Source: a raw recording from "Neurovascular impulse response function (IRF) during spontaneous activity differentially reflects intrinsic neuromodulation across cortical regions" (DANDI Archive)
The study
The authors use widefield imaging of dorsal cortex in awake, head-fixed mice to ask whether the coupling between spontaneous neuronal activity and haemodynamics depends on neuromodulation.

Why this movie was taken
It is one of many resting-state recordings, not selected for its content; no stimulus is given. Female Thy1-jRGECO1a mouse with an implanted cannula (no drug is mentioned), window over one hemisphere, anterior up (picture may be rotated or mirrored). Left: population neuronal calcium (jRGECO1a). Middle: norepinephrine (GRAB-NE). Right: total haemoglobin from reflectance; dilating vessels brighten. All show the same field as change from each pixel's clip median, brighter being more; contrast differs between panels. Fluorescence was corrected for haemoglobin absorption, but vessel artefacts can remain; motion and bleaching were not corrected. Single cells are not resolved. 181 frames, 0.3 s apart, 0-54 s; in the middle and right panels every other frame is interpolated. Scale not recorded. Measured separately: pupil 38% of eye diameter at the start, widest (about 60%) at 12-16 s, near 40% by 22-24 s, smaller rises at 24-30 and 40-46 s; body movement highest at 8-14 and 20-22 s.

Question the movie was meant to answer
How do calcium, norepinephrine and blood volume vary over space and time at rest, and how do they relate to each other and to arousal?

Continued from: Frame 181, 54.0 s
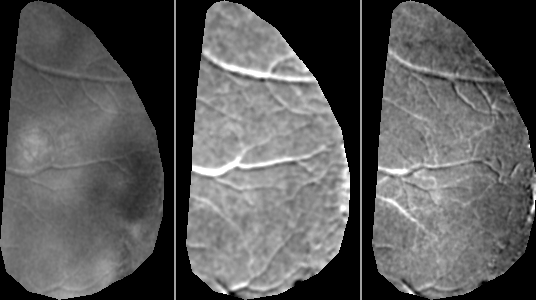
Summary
In this awake mouse, cortical blood volume followed local excitatory neurons during strong activity and a hemisphere-wide influence for the rest of the time, while noradrenergic signal was highest around peak arousal. From 0 to 6.6 s, neurons flickered regionally and blood volume briefly rose and fell. As movement began, calcium rose over the whole hemisphere and stayed raised until about 14.4 s, with sensorimotor populations firing most strongly at 7.8-8.7, 9.9-10.5 and 13.2-13.8 s. Each burst was followed within about 1-1.5 s by local hyperaemia, at 8.4-9.0, 11.4-12.0 and 15.0 s, the later ones building on what remained of the earlier. GRAB-NE was high around the widest pupil and peaked at 16.2 s.

Medial firing then subsided, apart from a brief burst at 21.9 s with a small local response, and lateral populations fired in short bursts. Blood volume instead swung across most of the hemisphere: high at 18.6, 21.6, 24.0 and 40.2 s, low at 20.4, 26.4, 29.4, 34.2, 43.2 and 46.2 s. The largest late dilation followed the deepest calcium trough, at 38.1 s. Medial neurons fired again at 52.8-53.4 s with movement, alongside a posterior-medial dilation that was largely still present at 54.0 s.

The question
The movie answers partly. Calcium had the largest shared change, the 7-14.4 s episode; outside it, activity was patchy, in bursts lasting about a second, and about half its variance from 15 to 51 s was shared by the hemisphere. Blood volume and GRAB-NE were more uniform, with roughly 70-75% shared. Blood volume was local after strong bursts but otherwise largely hemisphere-wide, sometimes rising while neurons were quiet (18.3, 21.6, 39.0-39.6 s). GRAB-NE and haemoglobin had no consistent relation: they opposed each other at 34.2, 40.2 and 43.2 s, but fell or rose together at 18.0, 20.4, 28.2 and 46.2 s (overall correlation about -0.1). In the study's mutant-sensor control, fluorescence opposes haemoglobin at least as strongly, jumps nearly as far between samples, rises locally with haemoglobin in the same way and also drifts with the pupil, so only the slow GRAB-NE rise near 9-18 s stands out, and not by much. Arousal matched both GRAB-NE and calcium there. Noradrenergic constriction is therefore unproven, and one recording cannot show that coupling depends on neuromodulation.

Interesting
1. Hyperaemia extended posterior to the active medial cluster (11.1, 14.7 s). The focus behind the cluster fired almost as strongly, so local drive may explain it; shared arterioles carrying dilation beyond the active neurons remain possible. Low confidence. Test by activating a small patch optogenetically and tracking individual arteriole diameters.

2. Local coupling varied. Strong medial bursts in high arousal gave excesses of about 1.5-2.6 µM; the weaker 21.9 s burst gave about 0.7 µM; lateral firing gave a clear response at 38.4 s but little after 29.4 or 42.9 s. Burst size and duration are the simplest explanation; region or arousal state could add to it. Low confidence, from few events. Test by evoking matched firing at both sites across pupil states, with and without adrenergic blockade.

3. Blood volume repeatedly swung hemisphere-wide every few seconds without matching calcium (18.3-24.0, 26.4-34.2 s). In the mutant-sensor mouse, imaged over both hemispheres, the two sides swing almost identically, so a shared drive is likely there too. Arterial pressure, breathing or vasomotor drive could cause it, though in other work movement-driven dilation depends on local neurons, since muscimol blocks it (PMC8802326). Moderately sure of the swings, unsure of their cause. Test by recording blood pressure and respiration with both hemispheres, with two-photon measurement of vessel diameter.

